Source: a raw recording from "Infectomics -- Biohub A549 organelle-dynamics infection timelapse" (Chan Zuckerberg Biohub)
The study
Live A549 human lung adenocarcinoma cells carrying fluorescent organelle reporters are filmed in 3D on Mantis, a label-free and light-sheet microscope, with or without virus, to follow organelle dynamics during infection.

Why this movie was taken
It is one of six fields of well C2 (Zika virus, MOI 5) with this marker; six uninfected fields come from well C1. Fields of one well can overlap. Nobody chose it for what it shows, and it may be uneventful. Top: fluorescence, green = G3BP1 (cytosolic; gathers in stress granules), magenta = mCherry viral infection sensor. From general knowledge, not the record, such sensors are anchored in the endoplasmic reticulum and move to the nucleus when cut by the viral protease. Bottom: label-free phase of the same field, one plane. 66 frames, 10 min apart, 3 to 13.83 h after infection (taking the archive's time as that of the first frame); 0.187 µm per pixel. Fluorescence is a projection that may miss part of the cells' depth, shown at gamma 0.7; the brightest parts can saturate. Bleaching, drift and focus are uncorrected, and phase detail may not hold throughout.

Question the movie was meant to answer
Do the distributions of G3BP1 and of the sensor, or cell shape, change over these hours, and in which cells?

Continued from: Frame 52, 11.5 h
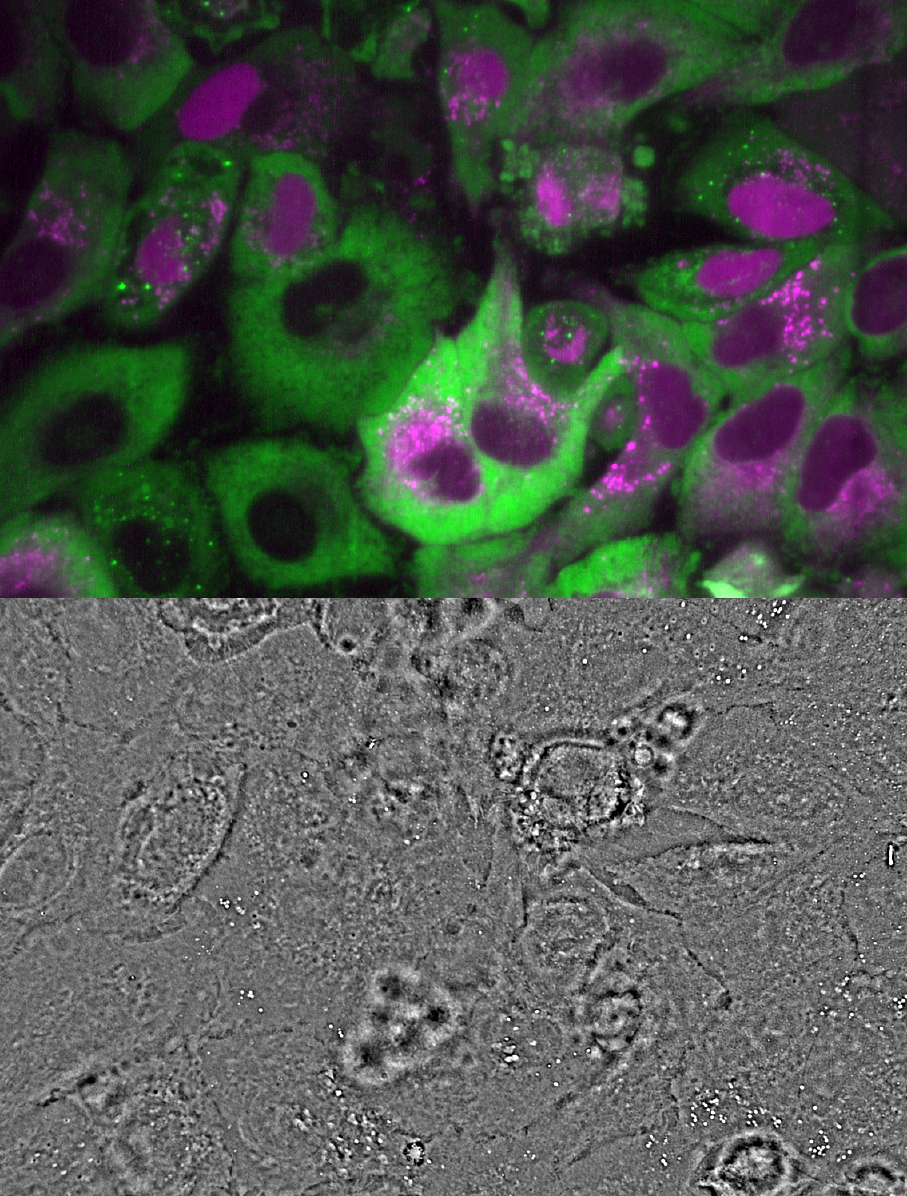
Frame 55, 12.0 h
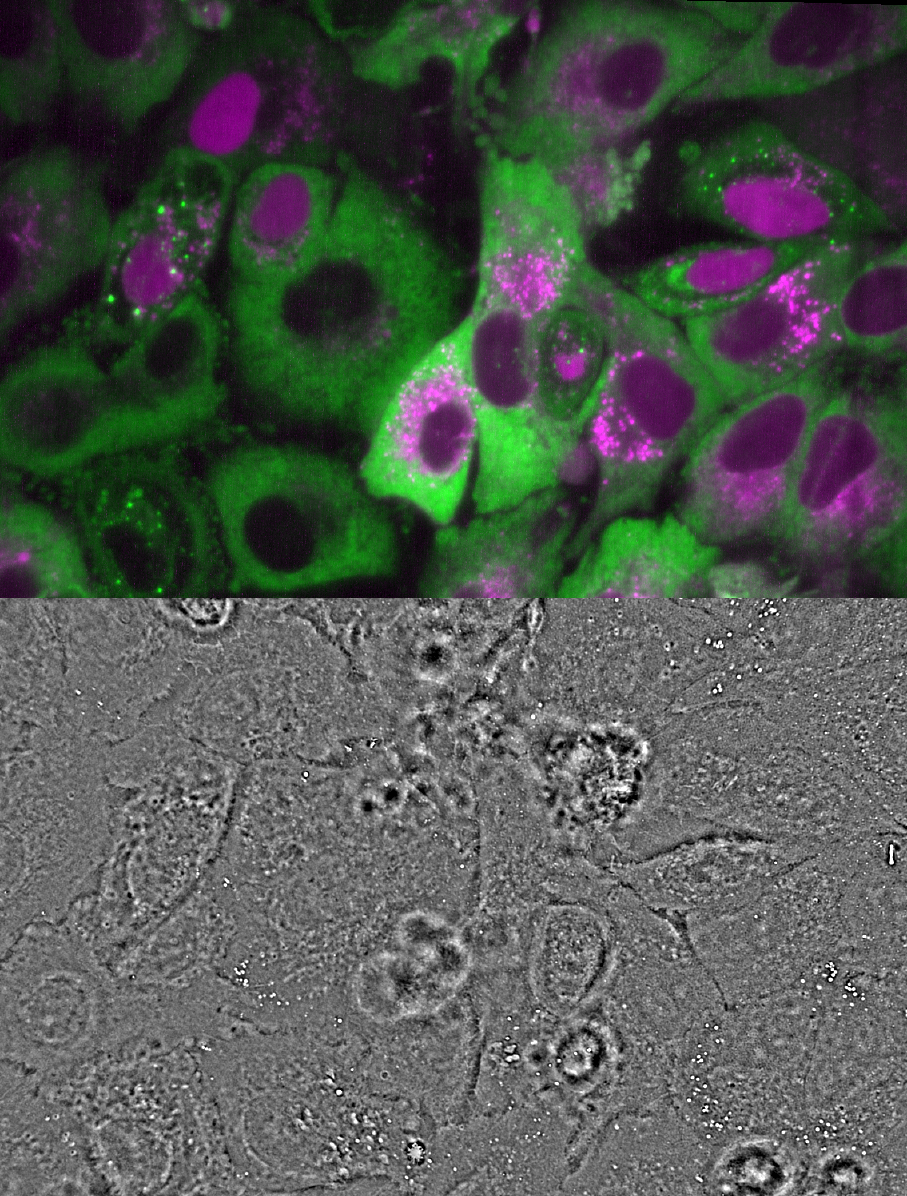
Division, death and gap-filling all happen within 30 min. The low-sensor cell above the puncta-bearing one rounds up at 11.7 h, with retraction fibres anchoring it and G3BP1 filling the former nuclear space. It has two daughters by 11.8 h, which are re-spreading by 12.0 h. Their nuclei stay sensor-poor, as expected with little soluble mCherry to import.

The sensor-positive cell left of the apoptotic binucleate remains probably dies. It is spread at 11.7 h, with a bright nucleus, but by 11.8 h its nuclear sensor is gone and only G3BP1 blebs remain. The smaller crowded daughter is reduced to a faint sensor ball beside its neighbours, confirming its failure. The cells that die thus had sensor-filled nuclei, and the one that divides has a dark one.

The G3BP1-rich cell broadens its leading process, moves its probable lysosomes ahead of an elongating nucleus and parts from its partner, as in directed migration; both keep dim nuclei.

G3BP1 clumps coarsen in the left-hand cell, and puncta regroup in the low-sensor cell as spaces reopen, so stress granules remain unproven.

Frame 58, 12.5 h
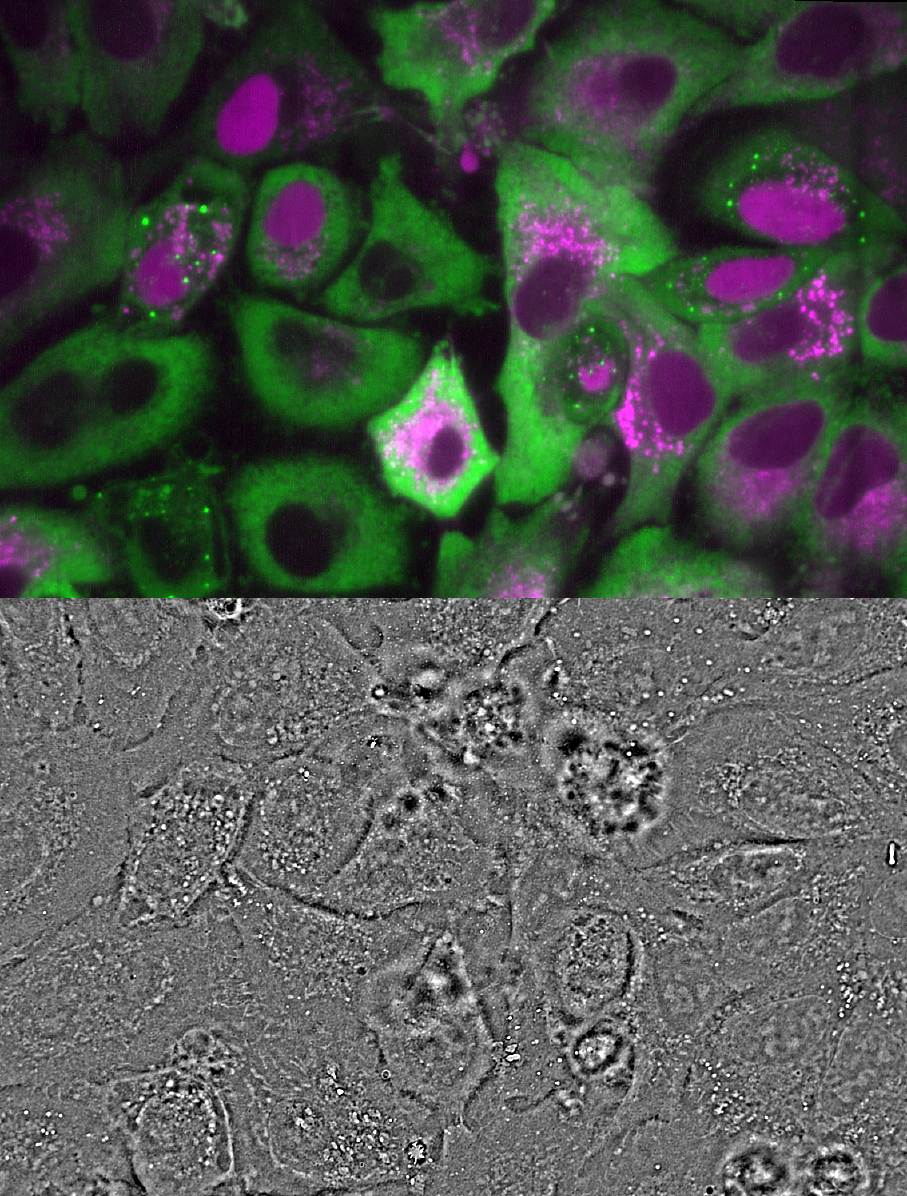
The large low-sensor cell in the middle, whose nucleus has stayed dark in sensor throughout, divides. It is still spread around an intact nucleus at 12.2 h, but by 12.3 h it has rounded, with retraction fibres around it and G3BP1 in the former nuclear space. By 12.5 h two daughters are re-spreading, the upper with a clear sensor-poor nucleus. The G3BP1-rich cell alongside becomes polygonal and pushes a spike into the vacated space. Its former partner broadens toward the apoptotic binucleate remains, whose G3BP1 blebs disappear while a granular body persists.

The low-sensor daughters born at 11.8 h now appear as two nuclei within one smooth outline. Cytokinesis may have regressed, producing a binucleate cell, though tightly apposed daughters could look the same.

G3BP1 puncta become clearer in the crowded larger daughter and persist in the upper-right cell without obvious vacuoles, modestly supporting stress granules; both cells have bright nuclei. The puncta-bearing low-sensor cell narrows and turns coarser in phase, through retraction or early failure. The upper-left cell, which carries almost no G3BP1 reporter, gains further nuclear sensor over this half hour, so protease activity probably still continues.

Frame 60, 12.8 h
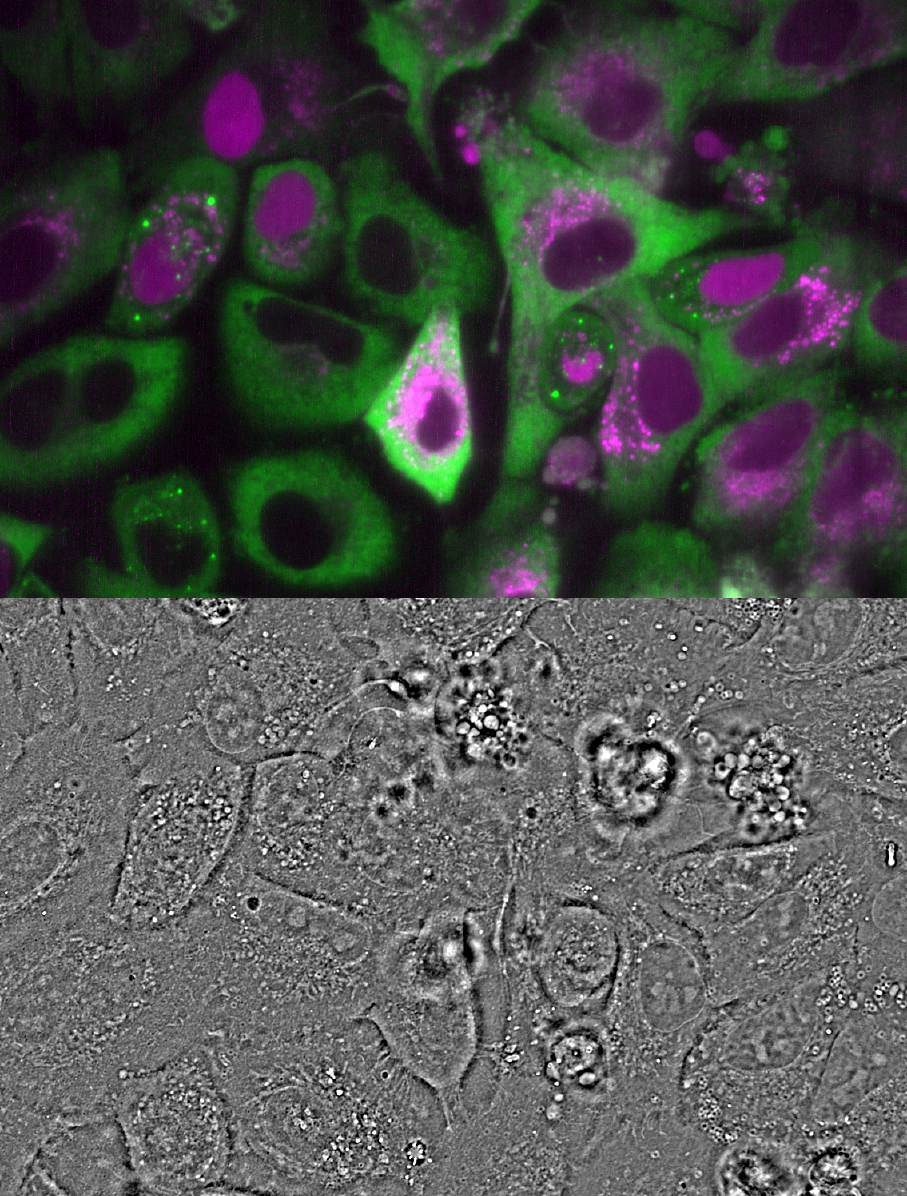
The upper-right sensor-positive cell dies within 10 min, almost certainly by apoptosis. At 12.5 h it is spread, with a full nucleus and G3BP1 puncta; by 12.7 h it has contracted, leaving bare space, and by 12.8 h it is a grape-like cluster of blebs with sensor in a detached ball and scattered fragments. Its nuclear sensor had more than doubled since its birth by division near 6 h and then stayed high for about four hours, so death followed prolonged probable protease activity, without a final surge. Its puncta preceded death, but do not prove a stress-granule response.

Puncta do not always mean death. The lower-left low-sensor cell regains smooth cytoplasm and a rounded outline, and the left-hand cell also refills while its clumps become fewer. In the crowded larger daughter, one punctum enlarges, perhaps by fusion.

The G3BP1-rich migrating cell's former partner sends a tapering process toward the newly vacated space. The low-sensor daughters still show two nuclei in one outline, favouring failed cytokinesis.

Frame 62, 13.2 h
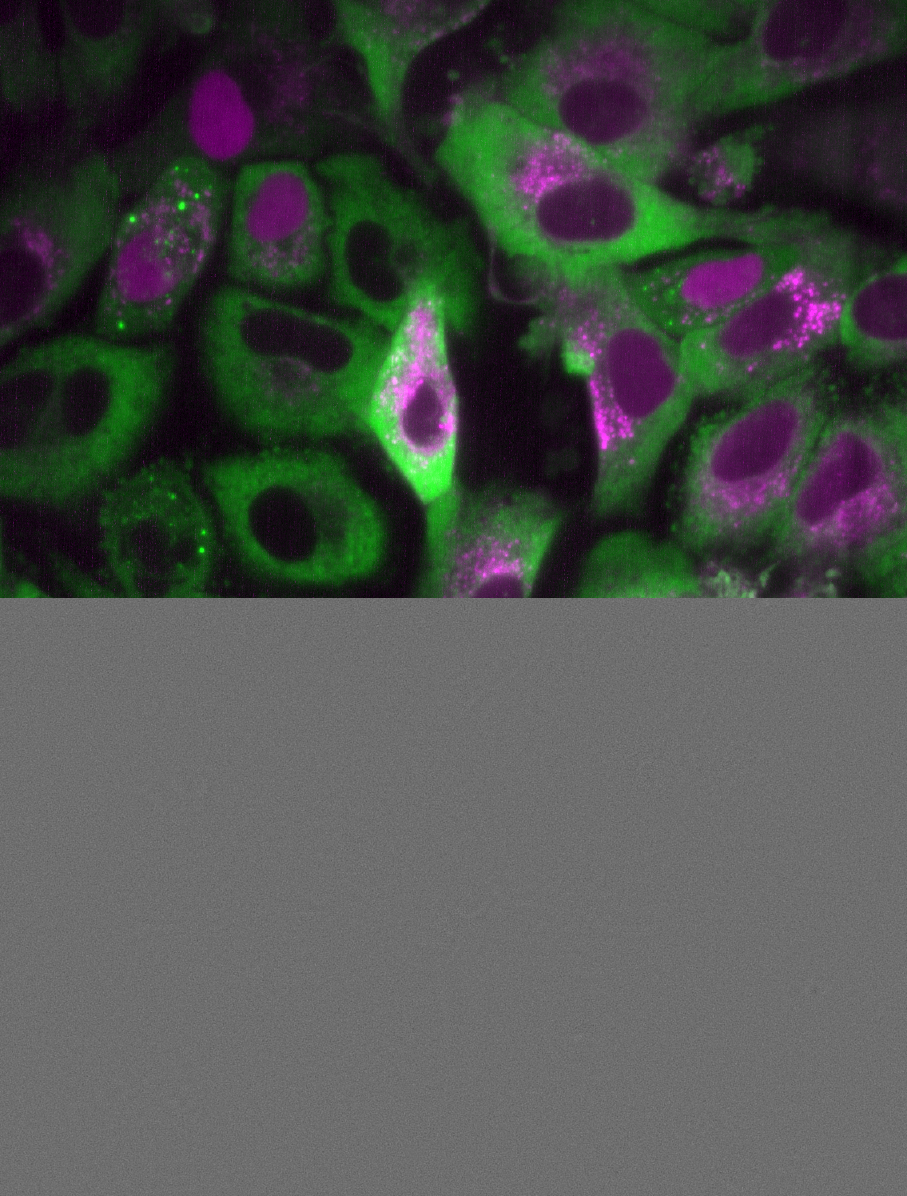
The crowded larger daughter dies and its place empties. It is rounded, with G3BP1 puncta, at 12.8 h; by 13.0 h its G3BP1 dims and its sensor shrinks to a small remnant, and by 13.2 h it is gone. Puncta again preceded death, which does not identify them as stress granules. The G3BP1-rich cell that cupped it withdraws its lower arm over the same 20 min, leaving fragments beside the sensor-rich neighbour, so lost support may have helped the daughter detach. The sister's sensor ball and the upper-right apoptotic cell's sensor ball also vanish, probably by detaching, although a focal shift could hide raised remains.

The lower-left low-sensor cell turns ragged, with a fringe of peripheral specks, coarse phase texture at 13.0 h and a blurred nucleus. Retraction with edge protrusions would explain this as well as early death, and its outline stays closed. Phase is featureless at 13.2 h and cannot test this. The left-hand cell keeps its puncta and its bright nucleus.

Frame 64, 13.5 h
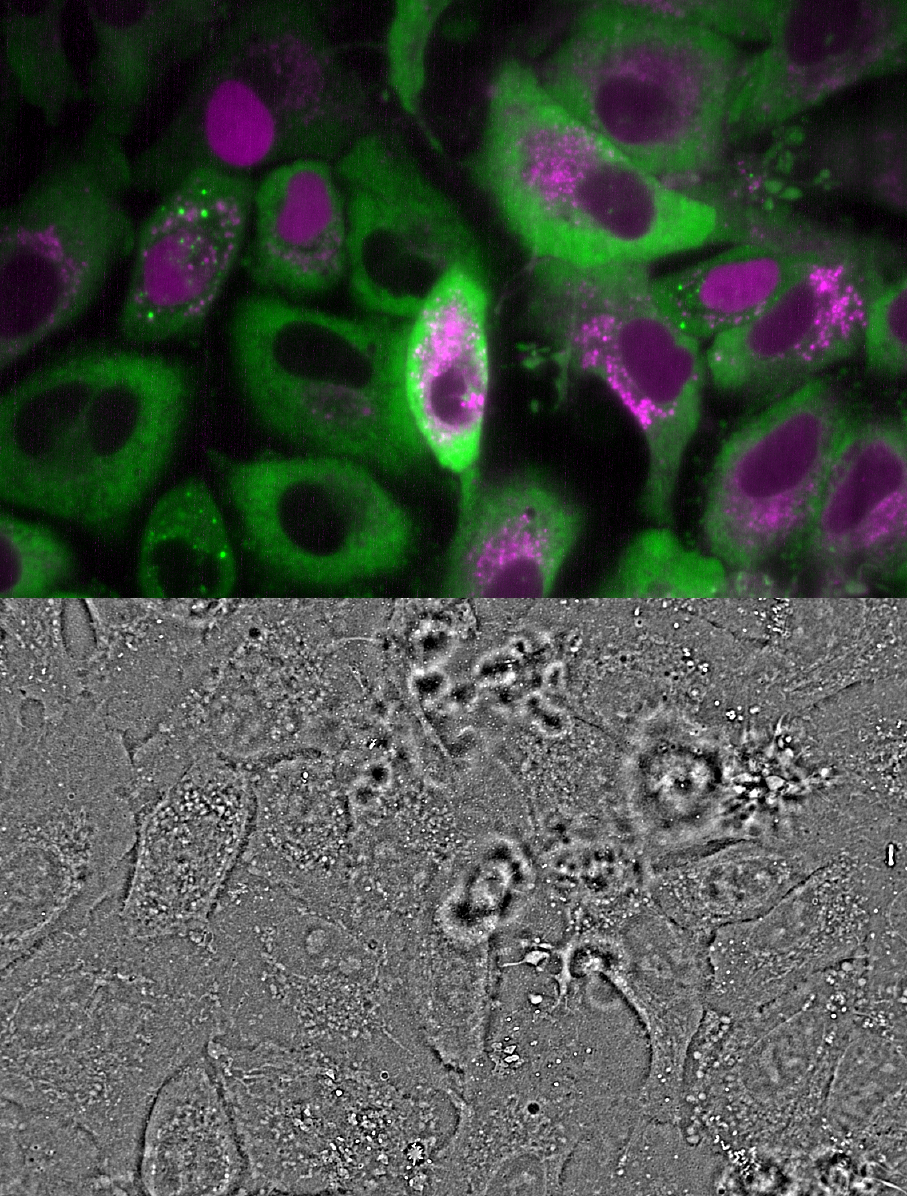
The lower-left low-sensor cell is still alive. Between 13.3 and 13.5 h its ragged margin draws into a smooth, narrow teardrop and its cytoplasmic G3BP1 recovers, while phase again shows a continuous cell edge. G3BP1 puncta survive this recovery, so they do not simply mark loss of membrane integrity, although contraction could also concentrate the cytosol.

The brightest G3BP1-rich cell shortens its tapered ends and becomes oval, probably by retracting its processes. The sensor-rich neighbour stays spread, with probable lysosomes lining its concave edge, while the fragments beside it scatter. The upper-right apoptotic blebs also separate and lose most of their sensor. Returning phase shows rounded, out-of-focus bodies and clusters above or among living cells; some vanished remains may therefore lie outside the fluorescence projection rather than having washed away.

Puncta also persist in the left-hand cell and in a small cell beside the sensor-rich neighbour, both with strong nuclear sensor, while both G3BP1-rich cells keep dim nuclei and smooth G3BP1.

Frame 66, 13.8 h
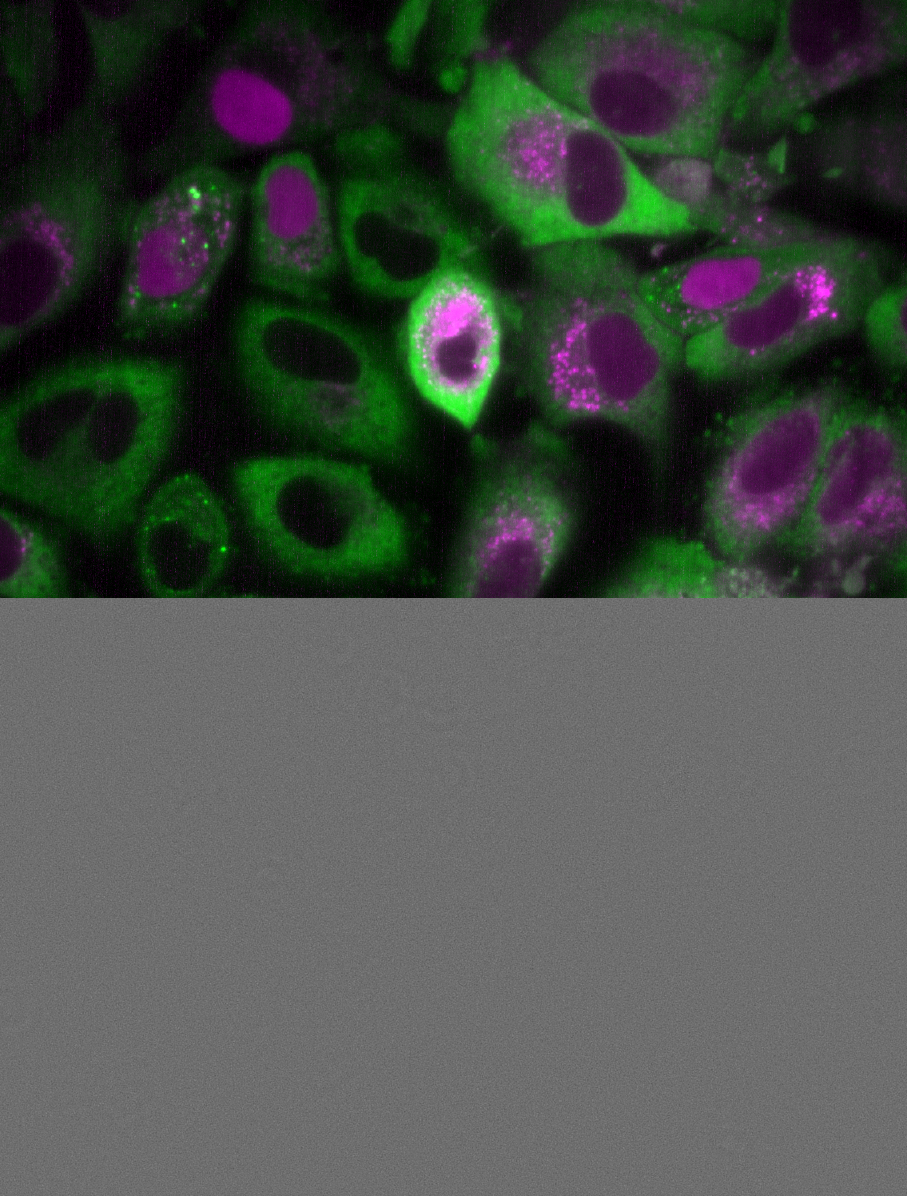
The brightest G3BP1-rich cell keeps rounding up: its lower taper shortens at 13.7 h and the trailing strand separates or fades by 13.8 h, as expected if rear adhesions release under tension. Its intact, dim nucleus and crowded sensor argue against mitosis or blebbing so far. The sensor-rich neighbour also seems to lose its tail, but thin margins dim in many cells and phase is blank, so an upward focal shift could explain that. Rounded, sensor-containing bodies appearing beside the upper G3BP1-rich cell support my suggestion that dead remains sit above the layer.

G3BP1 puncta persist in the small cell with strong nuclear sensor and cluster at one end of the left-hand cell. The lower-left cell becomes rounder and hollow-looking again, so its recovery remains uncertain.

Over the whole movie, sensor moved into the nuclei of a subset of cells from about 5.5 h, and most vacuolation, puncta and death appeared in those cells, hours after the rise began. The lower-left cell, with almost no sensor, cannot be placed. This pattern fits viral protease activity preceding damage, though whether the puncta are stress granules remains unresolved.

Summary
A Zika sensor should release mCherry to the nucleus when the viral protease becomes active, while G3BP1 condenses if translation stalls under stress. At 3.0-5.5 h, G3BP1 was smooth and nuclear sensor no brighter than cytoplasm. Cells ruffled, crawled and divided (from about 5 h), and sensor refilled daughter nuclei within about 10 min, revealing an existing soluble pool.

From about 5.5 h sensor moved into interphase nuclei in a subset of cells. The binucleate cell's nuclei doubled by 6.3 h and were four to five times brighter by 11 h, as its cytoplasm lost sensor; other cells followed on their own schedules. Vacuoles opened around 7.7-8.2 h, sometimes reversibly, and G3BP1 puncta spread from about 8.5 h. Deaths began around 8.5 h and included the binucleate cell (11.2 h) and upper-right cell (12.7 h). Division continued to 12.5 h, mostly in cells with dim nuclei, and survivors moved into gaps.

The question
Yes, in a subset. Sensor redistribution: nuclei rise about 2.5- to 5-fold in the binucleate, left-hand, upper and upper-right cells and one G3BP1-rich cell, but stay flat in the lower-right cell and the middle low-sensor cell. Tracked nuclei in an uninfected field also stay flat, and no nuclei turn bright in sampled frames of two such fields, so exposure or focus cannot explain it. Related reporters show the same slow nuclear rise in dengue-infected but not mock cells (PMC9640912). G3BP1: small bright specks roughly triple by 9.5-12.5 h, with no comparable rise in uninfected fields. Shape: vacuolation, rounding and blebbing appear mainly in cells with bright nuclei, and were not seen as vacuolation or blebbing death in the sampled uninfected frames.

Dying cells with measurable sensor had bright nuclei, including a faint cell whose nucleus brightened about threefold before its puncta and death. The match is imperfect: some bright-nucleus cells survive to 13.8 h, and one divided. The upper-left bright-nucleus cell has almost no G3BP1 reporter, so it cannot show puncta. Infection itself was not stained, and stress-granule identity remains unproven.

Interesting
1. Vacuoles open and close over tens of minutes, and G3BP1 puncta often appear as they shrink. Viral ER remodelling, which can end in paraptosis-like death (PMC6971992), or osmotic stress could trigger condensation; trapped cytoplasm could mimic it. I am fairly sure of the sequence, less of its cause. Image ER and endosome markers with dextran uptake, then test puncta for poly(A) RNA, TIA1 and cycloheximide sensitivity.

2. In the left-hand cell G3BP1 gathers from about 8.7 h into a patch beside the nucleus, four to five times the surrounding cytoplasm. G3BP1 associates with Zika replication complexes (PMC6613768), so this may be a replication site; thick cytoplasm between vacuoles is the alternative. Confidence in the patch is high, in its meaning low. Stain for double-stranded RNA or NS5 after filming.

3. Three G3BP1-rich cells diverge: one fills its nucleus with sensor, vacuolates, forms puncta and blebs by 10.8 h, while two keep dim nuclei, smooth G3BP1 and migrate. High G3BP1 therefore did not protect the first; uneven viral entry or timing may separate them. I am confident of the fates, but there are few cells. Relate viral RNA or NS3 to nuclear-sensor onset and fate across fields.

